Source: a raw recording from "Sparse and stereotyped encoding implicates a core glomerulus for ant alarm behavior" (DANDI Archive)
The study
The authors image calcium in the antennal lobe, the brain's first smell centre, of living clonal raider ants (Ooceraea biroi) while giving odours, to ask how alarm pheromones are represented across glomeruli and how alike this is between individuals.

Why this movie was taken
It is one of many recordings with alarm pheromones, general odorants or a control, and belongs to the bilateral imaging set. Here a 91-day-old adult worker received the negative control, paraffin oil alone, from 2.3 to 7.3 s. Olfactory sensory neurons express GCaMP6s (ObirOrco-QF2, 15xQUAS-GCaMP6s; also ie1-DsRed); a glomerulus brightens as calcium rises. Two-photon imaging; both antennal lobes lie one above the other, right is anterior. Left panel: fluorescence, dim planes brightened up to 5-fold. Right panel: largest dF/F among the planes against the first two volumes, black 0% or less, white +150%; falls are not shown, and tissue movement or depth drift can cause speckle, patches or bright edges. Each frame is a maximum projection of 8 of 33 planes (35-140 µm deep, 15 µm apart), so depth is lost. Sideways movement was corrected per plane; bleaching was not. 40 frames, 0-47.18 s, about 1.2 s apart; pixel 0.77 µm.

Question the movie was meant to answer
Does fluorescence in either antennal lobe change during or after paraffin oil alone, and if so where and when?

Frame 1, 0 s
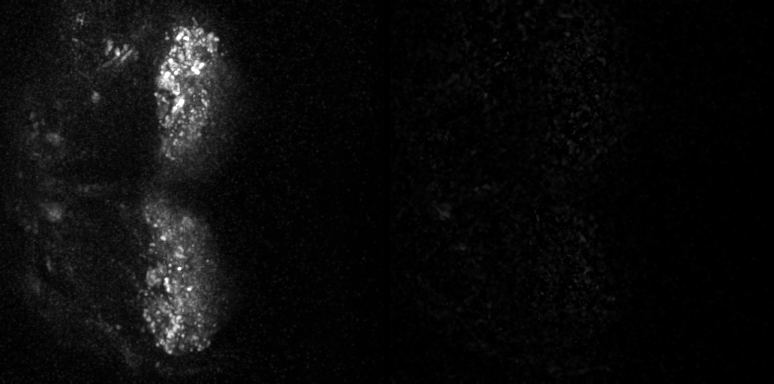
The ant's two antennal lobes, one on each side of the midline, are the first brain stations for smell. Olfactory sensory neurons in each antenna send axons here, and axons from neurons expressing the same receptor generally converge on one glomerulus, where they synapse with projection neurons and local interneurons. When an odorant opens a receptor-Orco channel, the neuron fires, calcium enters its terminals and GCaMP6s brightens, so the signal reports sensory input rather than the lobe's output.

This trial tests the solvent alone. Paraffin oil should carry little odour, so any response would reveal solvent odour, contamination or sensitivity to the airflow.

Before the stimulus, the terminals are at rest. Both lobes carry strong baseline fluorescence in granular clusters, where glomeruli from several depths overlap. The stronger signal in one lobe probably reflects expression, depth or tilt, because resting brightness is not a measure of firing. Dimmer rounded patches and strands lie posteriorly; their identity is uncertain. In dF/F no glomerulus-shaped group stands out, only faint speckle and a weak posterior patch near the midline. As this volume belongs to the baseline, these are probably noise, small tissue movements or slight spontaneous change, and cannot be a response to the oil.

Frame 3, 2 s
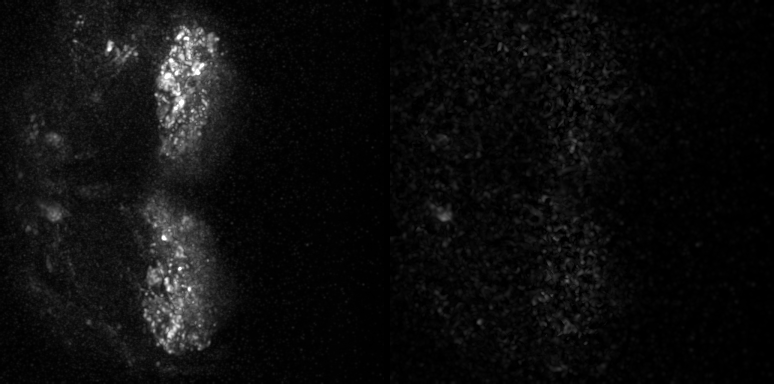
The olfactory terminals show no clear response as the oil pulse begins; this volume, at about 2.4 s, falls right around its onset. Faint dF/F speckle now covers both lobes and the tissue behind them, without filling any glomerulus-shaped region. Calcium entering the terminals of one receptor class should instead raise a compact glomerulus. Much of this step is expected: the first two volumes helped define their own baseline, which held their dF/F down, and this is the first volume compared with an independent reference.

The tissue has probably also shifted slightly in depth, since a small spot behind one lobe fades and individual granules in the other brighten or dim. Two patches flank the midline behind the lobes, the one on the dimmer lobe's side clearer at about 30% dF/F. In the fluorescence both dimmed by about a quarter at 1 s and have now recovered and passed their starting level. Their fluctuation therefore began before the oil, and a low second volume lowers their baseline, so movement or spontaneous change explains them better than smell.

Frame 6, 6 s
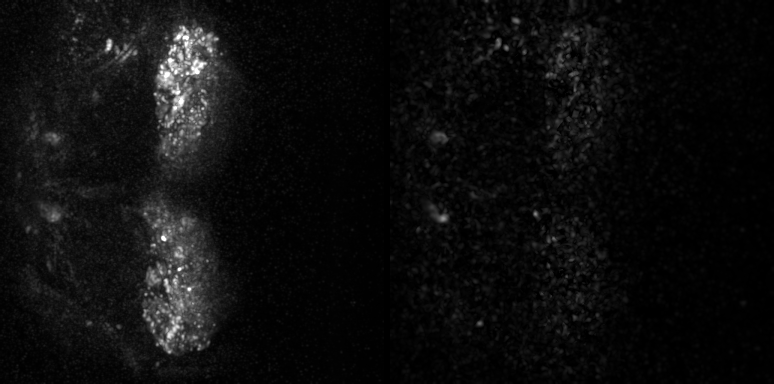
Well over three seconds into the oil pulse, the olfactory terminals in both lobes still show no clear sensory response. GCaMP6s is slow but sensitive, so receptor neurons firing steadily to the solvent should by now have lifted a whole glomerulus over successive volumes. Instead dF/F stays mostly speckle that rearranges from volume to volume. One faint rounded trace, at the posterior edge of the dimmer lobe at 4 s, weakens by 6 s. Grains in the brighter lobe become stronger at 6 s, but they are scattered. Weak or brief input could still hide in this noise.

The tissue itself moves at 6 s: the lobes shift apart by roughly half a micrometre, and the granules and the structures behind them change together. The two patches flanking the midline fade together at about 5 s and return together by 6 s, the one nearer the dimmer lobe staying stronger. Shared brain movement through the focal planes fits this better than odour-driven calcium, though common spontaneous activity is possible. Spots beside the posterior strands and one at a lobe's medial edge also brighten; these small rises probably reflect displacement too.

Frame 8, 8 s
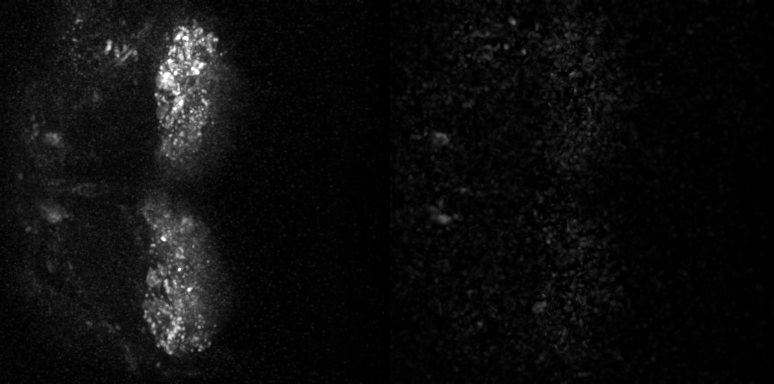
The oil pulse ends at about 7.3 s, and this volume, at about 8.5 s, is the first clearly after it. The olfactory terminals went through the whole pulse without a sustained glomerular rise, and they show no broad rebound at its end. GCaMP6s decays slowly enough that strong input late in the pulse should still be visible now. Speckle in the brighter lobe stays as strong at 7 s as at 6 s, but as scattered grains, and it fades by 8 s. Both lobes remain slightly apart through these volumes, so displacement is a better explanation than one receptor class firing.

A rounded patch stands out at the posterior edge of the dimmer lobe, where only a faint trace was present at 4 s and again at 7 s. At a little over 20% dF/F it is now the strongest patch in that lobe and compact enough to be part of a glomerulus. Its traces during the pulse make a slow or delayed response possible, but only persistence would make it a convincing candidate.

The paired patches behind the lobes hold through 7 s, then weaken together. The spot at the lobe's medial edge was gone by 7 s, supporting a transient shift.

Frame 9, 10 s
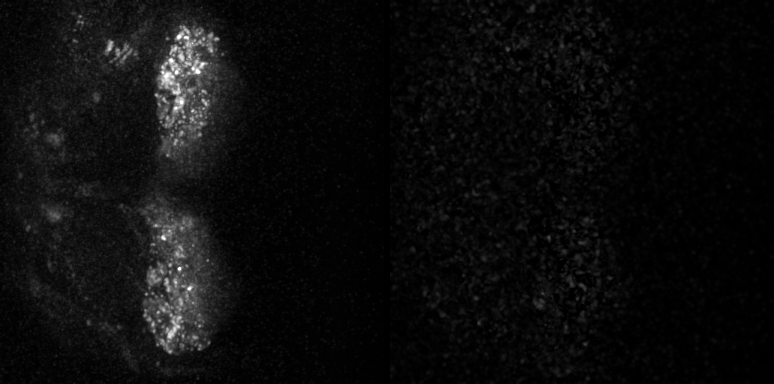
About 2.4 s after the oil ends, the olfactory terminals in both lobes show no broad delayed response. The patch at the posterior edge of the dimmer lobe is weaker than at 8 s, about 17% against 23% dF/F, but it is still the strongest patch in that lobe and sits at the same place. It has not filled a glomerulus, so it remains a weak candidate for delayed sensory input.

The paired patches behind the lobes drop out of dF/F together within one volume, although both structures remain visible in the fluorescence. At the same moment the two lobes move back to their starting separation, speckle weakens in both lobes, and granules and posterior strands change in relative brightness. A small tissue shift, sideways and probably in depth, would explain all of this at once.

The patches were raised from 2 to 8 s, with a dip at 5 s, so they roughly bracket the oil. This could mean that air flow or a reaction of the ant moved the brain, or that both structures shared activity; one trial cannot separate these from coincidence.

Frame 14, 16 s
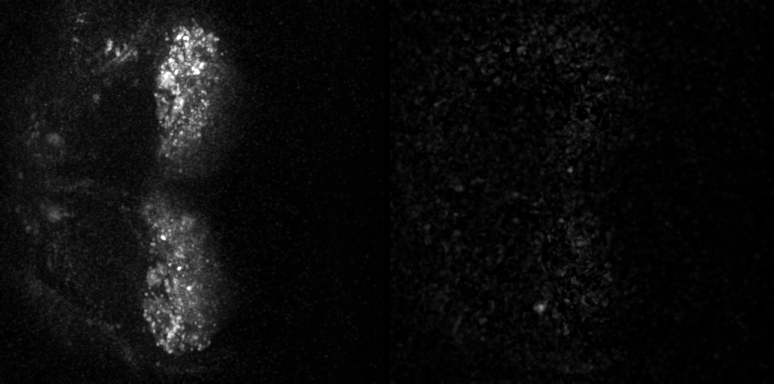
One small site in the olfactory terminals, at the posterior edge of the dimmer lobe, now holds a raised signal. It strengthens at 11 s, peaks near 37% dF/F at 13 s and stays in every volume to 16 s. It outlasts the speckle and is a real local change: in the fluorescence too, the site gains about 20% relative to the rest of its lobe.

Whether it reports calcium is less clear. Most of its rise came after the oil ended, it has no visible partner in the other lobe although both antennae presumably met the same air, and it is only about 6 µm across at half height, at most part of a glomerulus. It is also uneven in time: dF/F drops by about a third at 12 and 14 s and recovers in the next volume, which is fast for GCaMP6s. Spontaneous firing or a late, one-sided input could lie beneath this, but small shifts in focus must contribute, because the posterior strands beside both lobes change in shape and sharpness over the same seconds.

The paired patches behind the lobes return only at 12 s, again together. The medial end of the brighter lobe flickers for one volume at 13 s; no other glomerulus-like region rises steadily.

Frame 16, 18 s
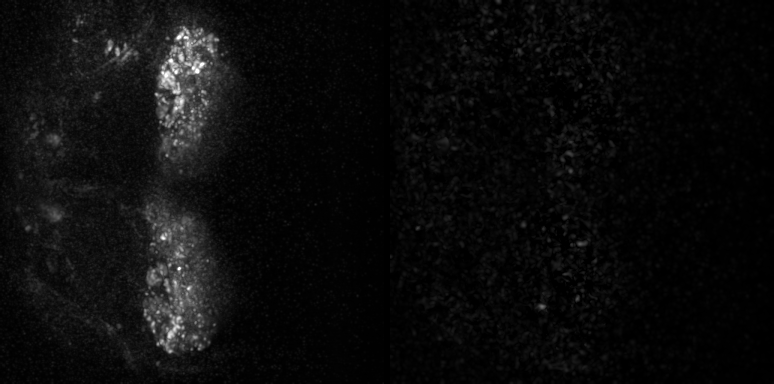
The one raised site in the olfactory terminals, at the posterior edge of the dimmer lobe, is now weakening: it drops to about 25% dF/F at 17 s, as it did between stronger volumes before, but this time it does not recover and is a small spot of about 20% by 18 s, almost 11 s after the oil ended. Calcium being cleared from a few terminals could produce such a decline, since GCaMP6s also falls over seconds. A structure drifting out of a focal plane could too, and the midline strand behind the lobes changes in sharpness over the same volumes, so the fall alone does not settle the matter.

A small spot at the posterior edge of the brighter lobe stands out only at 17 s. It does not mirror the first site and has sunk into the speckle by 18 s, so it is not a convincing bilateral partner. The paired patches remain visible in fluorescence but nearly absent from dF/F, with only the one on the brighter lobe's side faintly traceable at 18 s. Neither lobe shows a sustained rise across a whole glomerulus.

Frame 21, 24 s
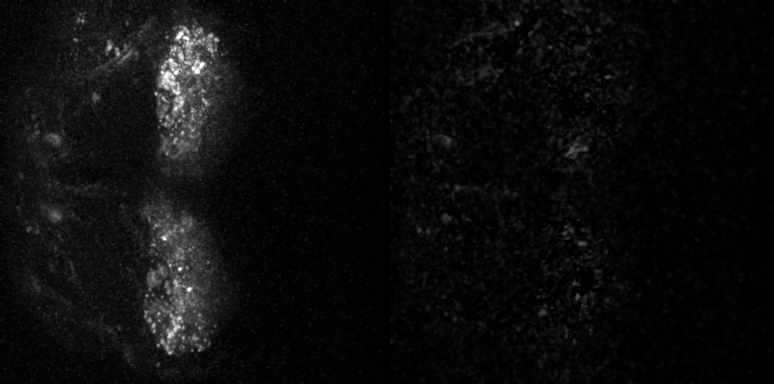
The olfactory terminals at the medial end of the brighter lobe now show raised signal. A faint patch appears there at 21 s, together with the midline strand behind the lobes; both are gone at 22 s. The site is diffuse at 23 s and gathers by 24 s into an uneven streak roughly 16 by 8 µm. Spontaneous firing of one receptor class could contribute, but nearly 17 s after the oil ended, a direct response to the solvent is unlikely.

Tissue movement is the better explanation. From 21 s the two lobes sit about 0.4-1.1 µm further apart than at the start, so the brain has changed shape slightly. In the fluorescence, the raised streak follows a thin curved rim beside a dark oval that was not clear in the first volumes, as if this part of the lobe had come into focus. At 24 s the paired patches behind the lobes return to dF/F, the one on the brighter lobe's side more strongly, along with the midline strand and strands behind the brighter lobe.

The earlier site at the posterior edge of the dimmer lobe is still clear at 19 s, then fades to a flickering trace as the lobes move, with no matching rise in the other lobe.

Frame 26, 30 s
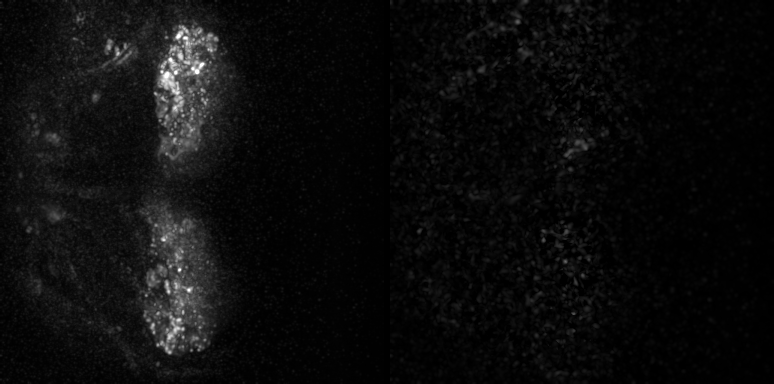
The olfactory terminals at the medial end of the brighter lobe hold their raised signal for much of this interval, so it is a recurrent local change rather than a single flicker. It stays compact through 27 s, breaks into faint grains at 28 s, then returns at nearly the same place at 29 s and remains, uneven, at 30 s, almost 23 s after the oil ended.

In the fluorescence, the curved rim and its dark oval remain visible at 28 s, slightly fainter, when dF/F nearly vanishes. The site is thus a structure that has moved into view and stays there; with a rim this thin, small shifts or modest dimming are enough to switch its dF/F on and off. The lobes also stay about 0.7-1.4 µm further apart than at the start. Signal along the strands behind the brighter lobe weakens at 28 s and returns at 29 s, which again fits shared movement, though repeated spontaneous firing of one receptor class remains possible. The paired patches behind the lobes fade by 25 s and are gone by 27 s, so the medial signal outlasts them; they probably lie at other depths.

The dimmer lobe shows only scattered grains, with no matching glomerular rise, and its earlier posterior site has not returned.

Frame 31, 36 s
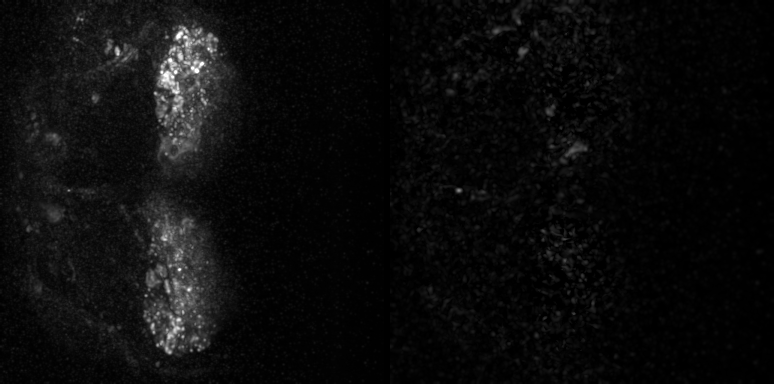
The olfactory terminals at the medial end of the brighter lobe still fluctuate locally, now about 29 s after the oil ended, far too late for a direct response to the solvent. Their signal holds at 31 s, scatters at 33 s, sharpens into a slanted streak at 34 s, breaks into fragments at 35 s and re-forms at 36 s. Near-loss and return within single volumes is fast for GCaMP6s, whose decay should bridge such gaps if firing were strong. The midline strand behind the lobes also strengthens at 34 s, weakens at 35 s and returns at 36 s, with a sharp spot along it. This supports small depth shifts, although repeated spontaneous bursts remain possible.

A small rounded site at the posterior edge of the brighter lobe is steadier: faint at 33 s, it persists to 36 s. It could be spontaneous calcium in part of one glomerulus or slow drift. The dimmer lobe shows only grains, with no matching rise.

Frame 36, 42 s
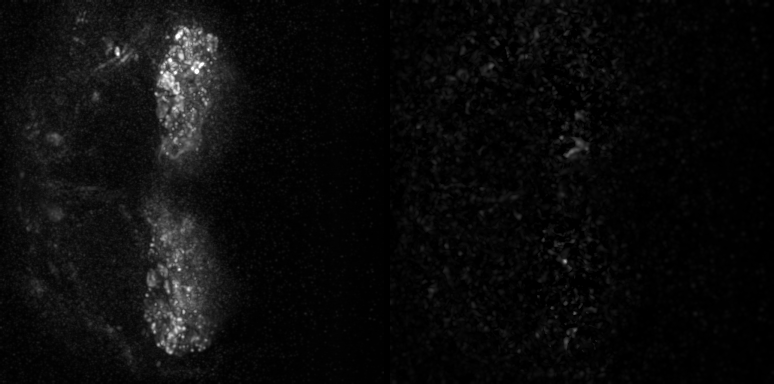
The olfactory terminals at the medial end of the brighter lobe lose their raised signal at 38 s, regain it by 39 s and keep it to 42 s, about 35 s after the oil ended. Its return at nearly the same place shows that this site differs persistently, if intermittently, from baseline. Its outline keeps changing, from a broad patch at 40 s to a curved streak at 42 s.

A curved outline alone does not exclude calcium. In honey bees, receptor axons of most glomeruli end only in the outer cortex and leave the core empty (PMC3807565), so a filling glomerulus can look like a ring. A ring should then rise and fall smoothly around its whole rim; here one edge flickers and changes shape, while the rim itself stays visible in the fluorescence at 38 s. Displacement remains the likelier cause, though spontaneous bursts are possible.

The site at the posterior edge of the brighter lobe fades at 38 s and is gone by 40 s.

In the dimmer lobe, several pinpoint grains toward its lateral end strengthen at 39-40 s, then subside. One nearer its medial end, visible since about 35 s, persists to 42 s. None fills a glomerulus. Signal also shifts along the strands behind the brighter lobe, consistent with continued tissue movement rather than a solvent response.

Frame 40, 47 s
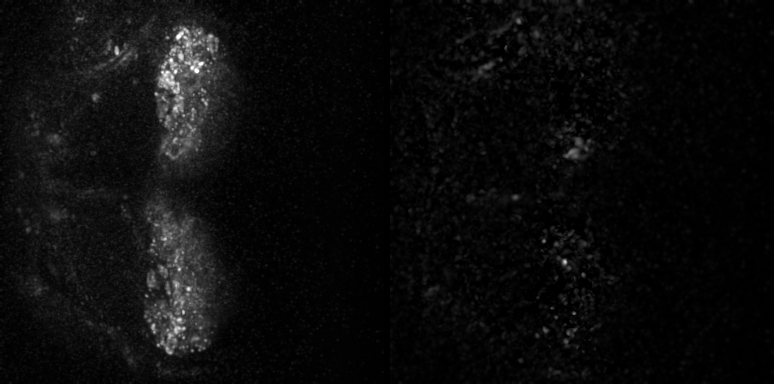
The olfactory terminals end the trial about 40 s after the oil stopped, with no whole-glomerulus response in either lobe. At the medial end of the brighter lobe, the raised signal disperses almost completely at 44 s, returns to the same place by 45 s and lasts to 47 s as an uneven, lobed patch. The curved rim beneath it stays visible throughout, and the lobes remain about 1 µm further apart than at the start.

The midline strand changes in step: a thin posterior stretch stands out at 44 s, then a spot further forward at 46-47 s. The strands behind the brighter lobe also form a compact streak from 45 s. Such linked switching fits tissue moving between depths, though spontaneous firing at the medial site cannot be excluded.

In the dimmer lobe, the pinpoint grain present since about 35 s persists and strengthens to 44-57% dF/F, and others return from 45 s, but at 3-6 µm they stay far smaller than a glomerulus.

Across the recording, fluorescence did change locally, but nothing in either lobe was time-locked to paraffin oil or convincingly bilateral. Only the paired patches behind the lobes roughly bracketed the pulse, along with tissue movement. Weak responses could still be hidden by noise and movement.

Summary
Olfactory sensory neurons carry odour signals from each antenna to glomeruli in the antennal lobe, where GCaMP6s brightens as calcium enters their terminals. In this ant, the terminals in both lobes kept strong, granular resting fluorescence, and no whole glomerulus rose during paraffin oil (2.3-7.3 s) or just after it.

Small local changes did occur. Paired patches behind the lobes fluctuated together before the oil, were raised from 2 to 8 s with a dip at 5 s, dropped out by 10 s and returned at times until about 25 s. A site about 6 µm across at the posterior edge of the dimmer lobe, a trace at 4 and 7 s, stood out from 8 s, peaked near 37% dF/F at 13 s and faded after 19 s. The medial end of the brighter lobe flickered at 13 and 21 s, then rose, vanished and returned at nearly the same place from 23 to 47 s. Pinpoint grains strengthened in the dimmer lobe from about 35 s. The tissue moved too: the lobes shifted apart by roughly half a micrometre from 6 to 8 s, moved back by 10 s, and from 21 s sat about 1 µm further apart. Movement therefore probably caused much of this, though spontaneous firing remains possible.

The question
Partly answered. Fluorescence changed locally, but neither lobe showed a sustained glomerular response during the oil: volumes from 2 to 7 s contain speckle, strongest in the brighter lobe at 6-7 s as the tissue moved, a brief spot at one lobe's medial edge at 6 s and a trace at the dimmer lobe's posterior edge. Afterwards, that posterior site (clear from 8 to 19 s) and the brighter lobe's medial site (23-47 s) rose on one side only. The first is close enough to the pulse that a delayed response cannot be fully excluded; the second is too late to be a direct one.

A strong response is unlikely. In two trials of 4-methyl-3-hexanol in the same ant, a rounded glomerulus about 12 µm across in each lobe began to rise by about 5-6 s, passed 200% dF/F by 10 s and decayed smoothly over tens of seconds; nothing here resembles that in size, symmetry or smoothness. Noise, movement, uncorrected bleaching and a two-volume baseline could hide a weak response.

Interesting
1. The medial site in the brighter lobe repeatedly rises without an odour cue. Its signal follows a thin rim beside a dark oval that stays visible in the fluorescence when dF/F vanishes. This could be the outer cortex of a glomerulus, where bee receptor axons end (PMC3807565), drifting into focus. One receptor class might instead fire in spontaneous bursts, but I favour movement (fairly sure), because the rim became clear as the lobes moved apart. Single-plane traces, a calcium-insensitive reference channel and recordings with the antennal nerve cut would separate these.

2. The paired patches behind the lobes fluctuate together and roughly bracketed the pulse. Their early changes track the spacing of the lobes, so a shared shift is likely, perhaps set off by air flow or a reaction of the ant (a guess from one trial). Common activity is possible, and their identity is unknown: labelled processes, marker bleed-through and autofluorescence are all candidates. Spectral imaging, ants lacking GCaMP and antibody staining would identify them; repeated clean-air pulses with finer depth steps would test movement.

3. Resting fluorescence in the lobes is strikingly granular, with many grains still bright at 47 s. Large boutons could explain this, but in a 91-day-old ant some grains might be accumulated indicator or age pigment (a guess). Total lobe fluorescence did not differ between 2-3-week-old and 60-day-old GCaMP6s ants in other work (PMC11265976), though that does not test granularity or still older ants. Comparing young and old workers, with and without GCaMP, and testing whether the grains respond to a strong odorant, would distinguish them.

